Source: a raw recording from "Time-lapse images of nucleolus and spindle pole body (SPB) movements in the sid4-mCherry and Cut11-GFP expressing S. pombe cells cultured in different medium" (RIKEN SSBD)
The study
Live fission yeast grown in five media (YEA with 3% glucose, the reference here; YEA with 0.04% glucose; YEA with 3% glucose and NH4Cl; EMM; EMMG) were filmed to study how nutrients affect movements in the nucleus. Each medium was imaged on a single day.

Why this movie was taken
It is one of several fields in YEA, 3% glucose + NH4Cl (dose unknown), and was not selected for any event. Single grey panel: Cut11-GFP (488 nm), marking the nuclear envelope. There is no red channel, so nucleolus and SPB have no marker of their own. Spinning-disk confocal; each frame is a maximum projection of 41 planes 0.2 µm apart, lightly smoothed, with fixed contrast and no bleaching or drift correction. Envelopes can look like mottled discs, depth is lost, and cell bodies are only faint background. 61 frames, 30 s apart, 0.0 to 30.0 min; 512 x 512 px at 0.16 µm per pixel (about 82 µm across). Five wholly black frames are missing files, not events. No stimulus during imaging is recorded; temperature and time in the medium are unknown.

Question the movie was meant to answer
How do nuclei, seen by their envelopes, move or change in shape, number or brightness over 30 min in this medium, if at all?

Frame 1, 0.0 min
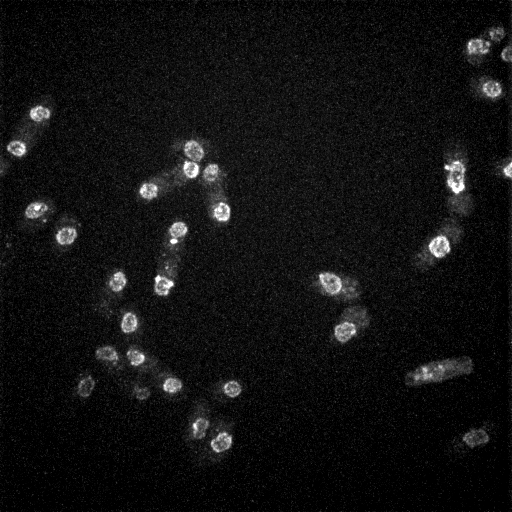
Each fission yeast nucleus is wrapped in an envelope that stays intact through mitosis, and Cut11 is a membrane-spanning protein that sits in its nuclear pores. In other work, Cut11 also gathers at the spindle pole bodies when they insert into the envelope at mitosis, while in interphase, microtubules pushing against the cell ends keep the nucleus near the middle. An anaphase spindle stretches the nucleus into a dumbbell and then splits it. The experiment asks whether added ammonium, on top of rich glucose medium, alters such movements and shapes; this field alone cannot supply the comparison.

Most nuclei look like interphase nuclei: compact, about 3 µm across, with mottled Cut11 expected from pore clusters projected through depth. Several lie in pairs roughly 6–9 µm apart, linked by faint cytoplasm, so they are probably sisters in cells that have finished nuclear division and are dividing or have just divided. No clear dumbbell is present.

Some nuclei depart from this. One at the right is elongated to about 5 µm, with bright knobs, which could be early anaphase or a deformed envelope. One sister nucleus has angular bright corners, and its partner has an intense body beside it, perhaps a Cut11-rich membrane aggregate. One cell at lower right glows throughout without a nuclear ring and is probably sick or dead.

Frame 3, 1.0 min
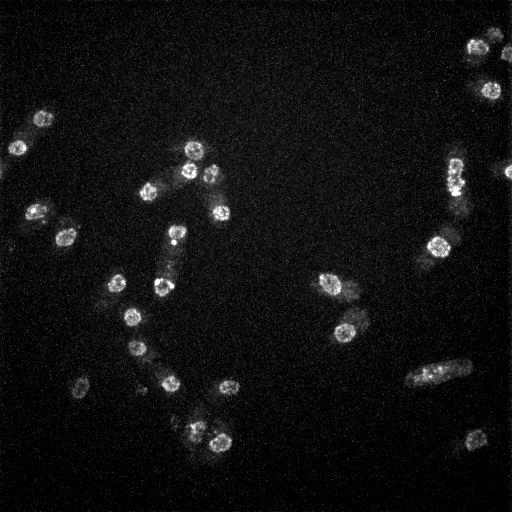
The elongated nucleus at the right is stretching along its cell's long axis, from about 5 to 6 µm in a minute, and now narrows in places between bright knobs. That speed suits early anaphase, when a spindle inside the intact envelope pushes the poles apart, but the beaded outline could still be a deformed envelope. Two separate daughter nuclei have not formed.

The bright material on the probable sisters persists: one nucleus carries two discrete bodies on its flanks, so the "angular corners" are better read as attached foci, and its partner's body stays beside its envelope. Cut11-rich membrane clusters seem likelier than spindle poles, given their size and this extra body.

Most other nuclei keep their size and place. In the left-hand chain, a faint nucleus disappears while its neighbours shift by about 1–1.5 µm. Loosely held cells probably moved, carrying that nucleus out of the imaged depth; nuclear breakdown is not shown.

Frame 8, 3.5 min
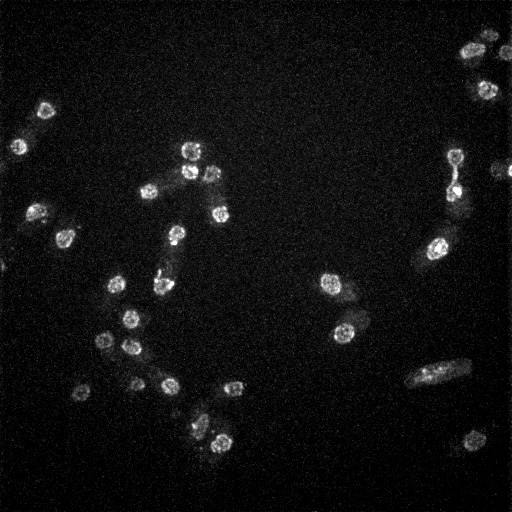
The elongated nucleus is in anaphase of a closed mitosis: its envelope has become a dumbbell, two round lobes joined by a thin Cut11-positive bridge. A waist forms by about 1.5–2 min, and the bridge then lengthens while the whole nucleus grows from about 6 to 8.5 µm. That is roughly 1 µm/min, in the range reported for fission yeast anaphase B, when the spindle pushes its poles apart. This settles the earlier doubt about a merely deformed envelope. The lobes are still connected, so division is unfinished, and the bright Cut11 body lies with one lobe, suggesting unequal inheritance if it stays there.

In the probable sister pair, one nucleus puts out a thin process toward its partner from about 2.5 min, and it is still there at 3.5 min. It may be surplus envelope drawn out by microtubules, though neither force nor membrane source is visible.

The faint nucleus that vanished is back from 1.5 min with its outline intact, supporting a brief loss from the imaged depth. Most other nuclei barely move.

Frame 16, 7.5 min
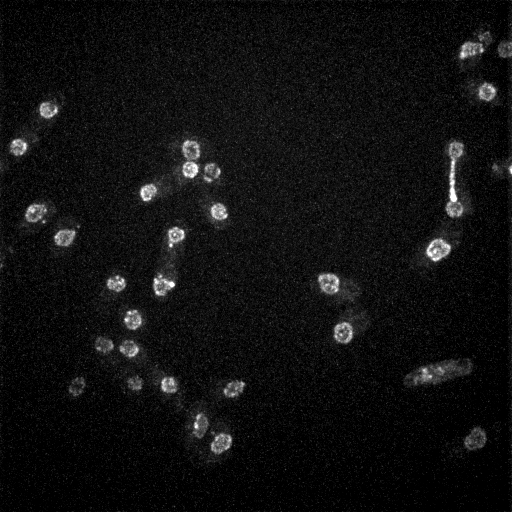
The dividing nucleus continues anaphase B inside a continuous envelope: it lengthens from about 8.5 to 12.5 µm, still near 1 µm/min, perhaps slowing after about 6 min. The Cut11-positive bridge more than doubles, from under 3 to about 6.5 µm, while the daughter lobes become compact. The envelope is thus being drawn into a tube around the elongating spindle, presumably by microtubules sliding apart at its midzone. The bridge has not visibly broken, so the nuclei remain joined.

The bright Cut11 body shifts from the flank of one lobe to its neck by 5 min, then narrows into the bridge end. This weakens my suggestion of unequal inheritance; it may be surplus membrane feeding the bridge, although overlap in the projection could mimic merging.

The sister nucleus's thin process is gone by 7.5 min, but its attached body remains, so that protrusion was temporary. Another nucleus becomes pointed at 5–6 min and rounds again, perhaps pushed by microtubules. Most others hold position.

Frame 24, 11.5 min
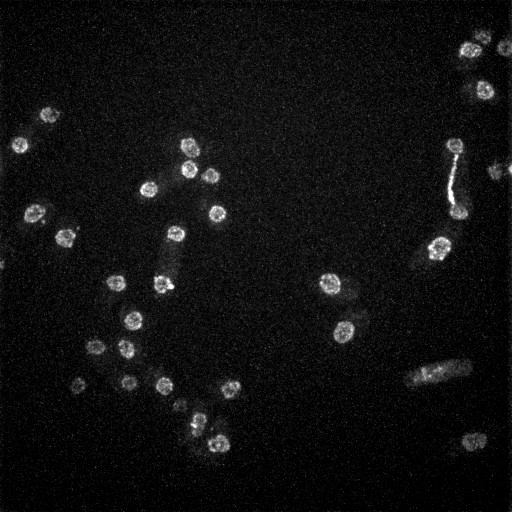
The dividing nucleus has finished lengthening: it grows from about 12 to nearly 13 µm by 8.0–8.5 min and then stays at that length through 11.5 min, against 1 µm/min earlier. The spindle has probably reached its full length or is pressing the daughter nuclei toward the cell ends. The Cut11-positive bridge bows from about 8.5 min, just as lengthening stops, and one daughter slips sideways until the bridge joins its flank. That timing fits a spindle buckling under compression, although a slackening membrane tube after spindle loss would look similar. In other work, selective removal of nuclear pores accompanies local opening of the bridge, which exposes the spindle and triggers its disassembly (PMC9018073). Here Cut11 thins beside one daughter but shows no clear gap, so separation is not yet demonstrated.

In the probable sister pair, the small body beside one nucleus nears its envelope and is no longer distinct by 10 min, perhaps reabsorbed or hidden by overlap, while its partner's bright body persists. Other nuclei only jitter and change outline slightly; a faint one fades and returns, again fitting movement in depth.

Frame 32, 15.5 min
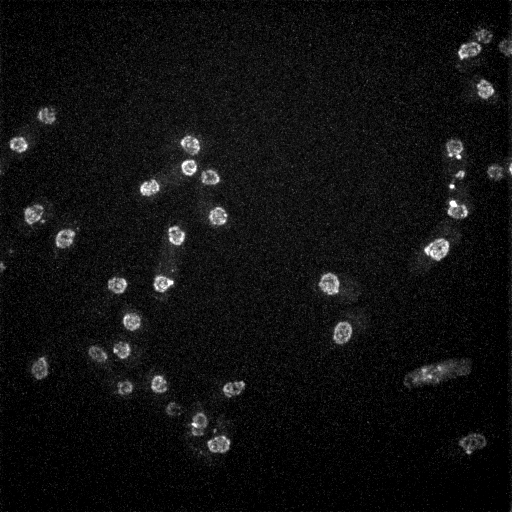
The dividing nucleus has now resolved into two daughters: the Cut11-positive bridge breaks up between 12.0 and 13.5 min, about 12 min after stretching began. It is still continuous at 12.0 min. The first gap, at 12.5 min, opens close to one daughter rather than in the middle; by 13.5 min the bridge is broken in several places, with its widest gap near the centre and a longer bright remnant on the other daughter. By 15.5 min only isolated foci remain. In other work, pores are sorted and removed within the bridge, the membrane opens locally at its centre and the spindle is then disassembled (PMC9018073). The wide central gap fits that sequence, but an off-centre first break and scattered beads suggest the Cut11-bearing tube also fragments elsewhere, and losing Cut11 is not itself proof of severed membrane. The remnants near the daughters are probably tube being drawn back, and those between them may be detached fragments. The daughters stay about 10.5 µm apart, so neither recoils when the bridge goes.

One faint nucleus at the lower left jumps about 4 µm within 30 s, then drifts and brightens; its whole cell probably moved. The sister nucleus keeps its bright body, while the large nucleus beside the divided cell is now pointed, possibly another transient deformation.

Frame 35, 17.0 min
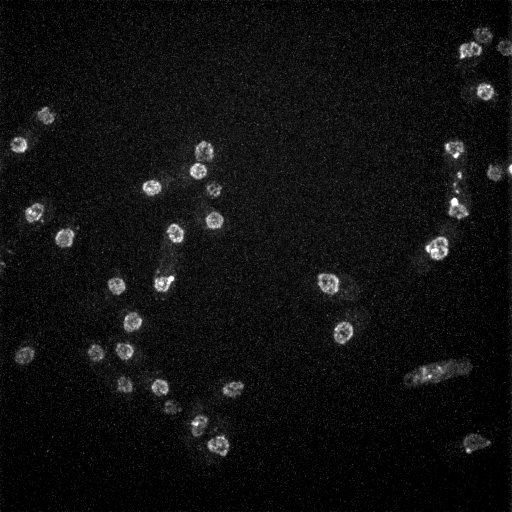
The two daughter nuclei are clearing up after separation: the Cut11-positive bridge remnants between them shrink, and by 17.0 min only a few dim specks remain. These are probably detached tube fragments dispersing or losing their pores. One daughter's remnant now sits against its envelope, consistent with being drawn back in, while its partner keeps a large bright one. The daughters stay about 10 µm apart, with no sign of recoil.

In the upper part of the left-hand chain, two nuclei fade to partial arcs at 16.5 min and reappear about 2 µm away, still roughly 6 µm apart, while the nucleus between them shifts too. Loosely held cells probably moved during the z-stack; the envelopes did not break down. The wandering lower-left nucleus travels another 3 µm, probably with its cell, and loses its point.

The sister nucleus's bright body swings about its flank but stays attached. The nucleus at lower right becomes pointed at 17.0 min, perhaps pushed by microtubules.

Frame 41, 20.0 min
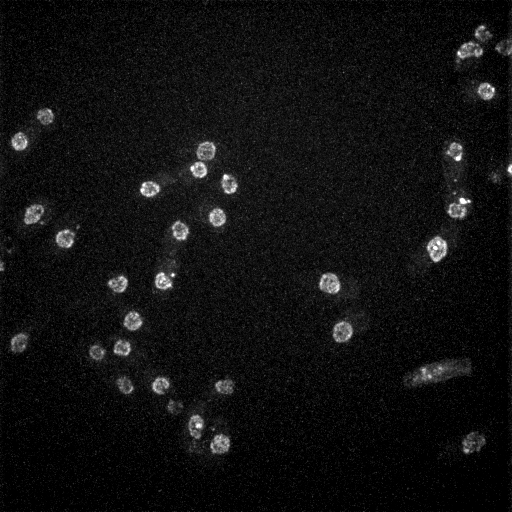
The nucleus beside the divided cell has probably entered mitosis. A bright Cut11 focus on its envelope from about 17.5 min resolves into two by 19.5–20.0 min, just under 1 µm apart. In other work Cut11 is recruited to the spindle pole bodies from prophase to mid-anaphase (PMC5981266), so these are likely duplicated poles being inserted and starting to separate; without a pole marker, pore clusters remain possible. The nucleus still keeps its interphase length of about 4 µm, so no spindle is stretching it yet.

The two daughter nuclei are returning to compact interphase-like shapes, and the tube that joined them is almost gone: by 20.0 min one faint Cut11 speck remains clearly between them. They sit just under 10 µm apart. One keeps a small bright remnant at its envelope, while its partner's large body swings to its flank and becomes irregular, so this surplus membrane is not yet reabsorbed.

In the probable sister pair, the bright body stands off as a separate dot at 18.5–19.0 min, nears the envelope again at 19.5 min, and is a smaller, separate dot by 20.0 min. It may be detached or held by a tether too thin to see. The pointed nucleus at lower right has rounded, supporting transient deformation, perhaps by microtubules. A faint chain nucleus brightens while moving about 2.5 µm, and another near the right edge fades, both probably moving in depth.

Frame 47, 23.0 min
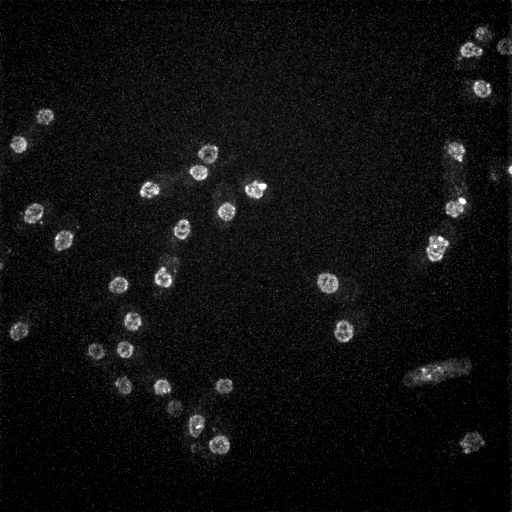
The nucleus beside the divided cell advances through early mitosis: its two bright Cut11 foci separate steadily, from about 0.9 µm at 20.0 min to 1.4 µm at 23.0 min, as expected if spindle pole bodies are moving apart around a short forming spindle. Its outline becomes lumpy, but it lengthens only slightly, so anaphase has not begun.

The two daughter nuclei continue clearing surplus envelope and draw slightly closer, from just under 10 to about 9.2 µm. No clear Cut11 speck remains between them, one daughter's remnant dims, and the other's irregular body rounds up into one bright focus that shrinks but is still not absorbed.

The upper-centre nucleus acquires a Cut11-rich body: a bright cap is clear by 21.0 min and by 23.0 min protrudes as a knob about 1 µm wide. This may be clustered pores or surplus membrane, though rotation could have exposed it. The nucleus meanwhile shifts about 4 µm, mostly after 22.0 min, yet its neighbour stays about 5.7 µm away, so linked cells may have pivoted together.

In the probable sister pair, the separate dot fades after 21.5 min as a small bump appears on the nucleus by 23.0 min; reabsorption is possible, not shown.

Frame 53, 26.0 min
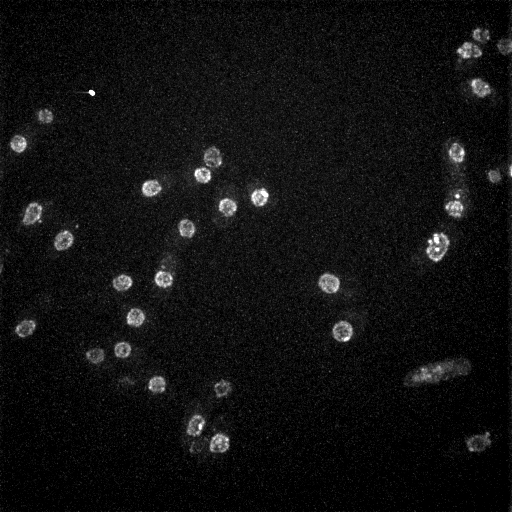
The nucleus beside the divided cell remains in a pre-anaphase stage: its two main Cut11 foci hold about 1.6 µm apart from 24.0 min, consistent with spindle poles on a short spindle that has stopped growing, as in metaphase. Further bright foci join them by 26.0 min, so the poles can no longer be picked out with confidence. The nucleus lengthens slightly to nearly 5 µm but has no waist, so anaphase is not shown.

The daughters of the completed division are still disposing of surplus envelope while staying about 9 µm apart. One has lost its remnant and become a smooth oval. The other's Cut11-rich body moves from the flank toward its sister's side from about 24.0 min, then stands clear as a smaller, fainter dot by 25.0 and 26.0 min. A fine tether could still hold it, perhaps with microtubules pulling, while its material is absorbed or lost.

The upper-centre nucleus's knob swings round the rim by 25.0 min and no longer protrudes at 26.0 min, leaving a bright patch. It may have flattened back into the envelope or lie over the nucleus in projection. The bump on the probable sister also subsides and that nucleus rounds up, though faint specks persist nearby. Two faint chain nuclei fade by 24.0 min, while one near the right edge returns, again fitting movement in depth.

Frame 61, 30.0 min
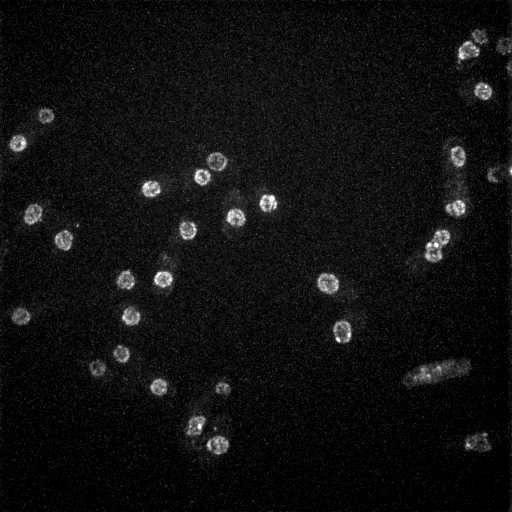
A second nucleus has probably entered anaphase of closed mitosis: the lumpy nucleus beside the divided cell pinches into two rounded lobes still touching at a Cut11-rich waist. It changes outline with little net lengthening until 28.5 min, is notched by 29.5 min, and is two-lobed and about 5.8 µm long at 30.0 min. This follows roughly ten minutes with paired Cut11 foci, a plausible span for spindle assembly before anaphase. A spindle is probably pushing the poles apart, though the brightest foci now lie near the waist rather than at the far ends, so they may be gathered pores or folded envelope. Separation is not shown.

Another large nucleus, lower in the field, now carries a similar pair: its single bright focus becomes two from about 27.5 min, roughly 1.5 µm apart by 30.0 min. It may be entering mitosis, but it has not changed length.

In the divided cell, the daughter's remaining body alternates between a bump on the envelope and a small separate dot, dims, and is no longer distinct at 30.0 min. Absorption is likely, though loss is possible. The daughters are now about 8.5 µm apart, a slow approach since separation.

The upper-centre nucleus's knob reappears by 26.5–27.5 min, so its apparent flattening was probably rotation. Most others only jitter. Without the reference medium, none of this can be attributed to ammonium.

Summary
Fission yeast divides its nucleus without dismantling the envelope: an internal spindle elongates, draws the envelope into a dumbbell and bridge, and the bridge is then resolved locally. Cut11, a pore-associated membrane protein that also gathers at the spindle pole bodies from prophase to mid-anaphase (PMC5981266), outlines these steps here; the spindle itself is inferred. One nucleus, elongated at 0.0 min, forms a waist by 1.5–2 min and lengthens at about 1 µm/min, slowing after 6 min. It stops near 13 µm at about 8.5 min, just as its bridge bows, probably under compression. The bridge signal breaks up at 12.0–13.5 min, first beside one daughter and then widely at the centre. The daughters become compact, clear their remnants unequally, and drift from about 10.5 to 8.5 µm apart by 30.0 min. A neighbouring nucleus shows probable mitotic entry: two Cut11 foci appear by 19.5–20.0 min, separate to about 1.6 µm by 24.0 min, and the nucleus pinches into two touching lobes at 29.5–30.0 min, probably the start of a second anaphase. Another nucleus shows a similar pair of foci from 27.5 min. Most others remain compact interphase-like nuclei with small movements and occasional transient points, perhaps made by microtubules. The diffusely glowing cell, probably dead, hardly changes.

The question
The movie answers it partly. Most nuclei keep their size and move little. Larger shifts, as at lower left (7.5–23.0 min) and upper centre (15.5–23.0 min), probably include whole-cell movement. Shape changes most in the dividing nucleus (0.0–15.5 min), then in the lumpy neighbour (23.0–30.0 min). Number clearly rises by one through division; the second division is unfinished, and other appearances and losses fit movement in depth. Brightness changes are mainly local, as Cut11-rich bodies form, move or fade and probable pole foci appear. General dimming cannot be separated from bleaching. Without the other media, spindle or cell-outline markers, no effect of ammonium can be judged.

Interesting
1. Cut11 alone may announce mitosis about ten minutes before the envelope changes shape. In the neighbour, paired foci separate steadily and then hold before it pinches. Pole bodies are the likely identity, but extra foci appear from 26.0 min and the brightest lie at the waist at 30.0 min. A pole marker such as Sid4 with labelled tubulin would test this.

2. Cut11-rich bodies may be leftovers of division. The probable sister pair at 0.0 min carries bodies, like the divided cell at 15.5 min, and has only faint specks by 30.0 min. The divided cell inherits its remnants unequally: one daughter is smooth by 26.0 min, while the other's body shrinks, stands off at times, and is indistinct at 30.0 min. A membrane tether could explain the stand-off, which is a guess; the upper-centre nucleus also gains a body without dividing here. A membrane marker, electron microscopy and many divisions would show whether this is regular.

3. The daughters approach by about 2 µm after separation, without immediate recoil. Microtubules may be re-centring each nucleus in its half of the cell. The approach is fairly secure, its cause is not; tracking cell ends and septum, with brief microtubule depolymerisation, would test it.

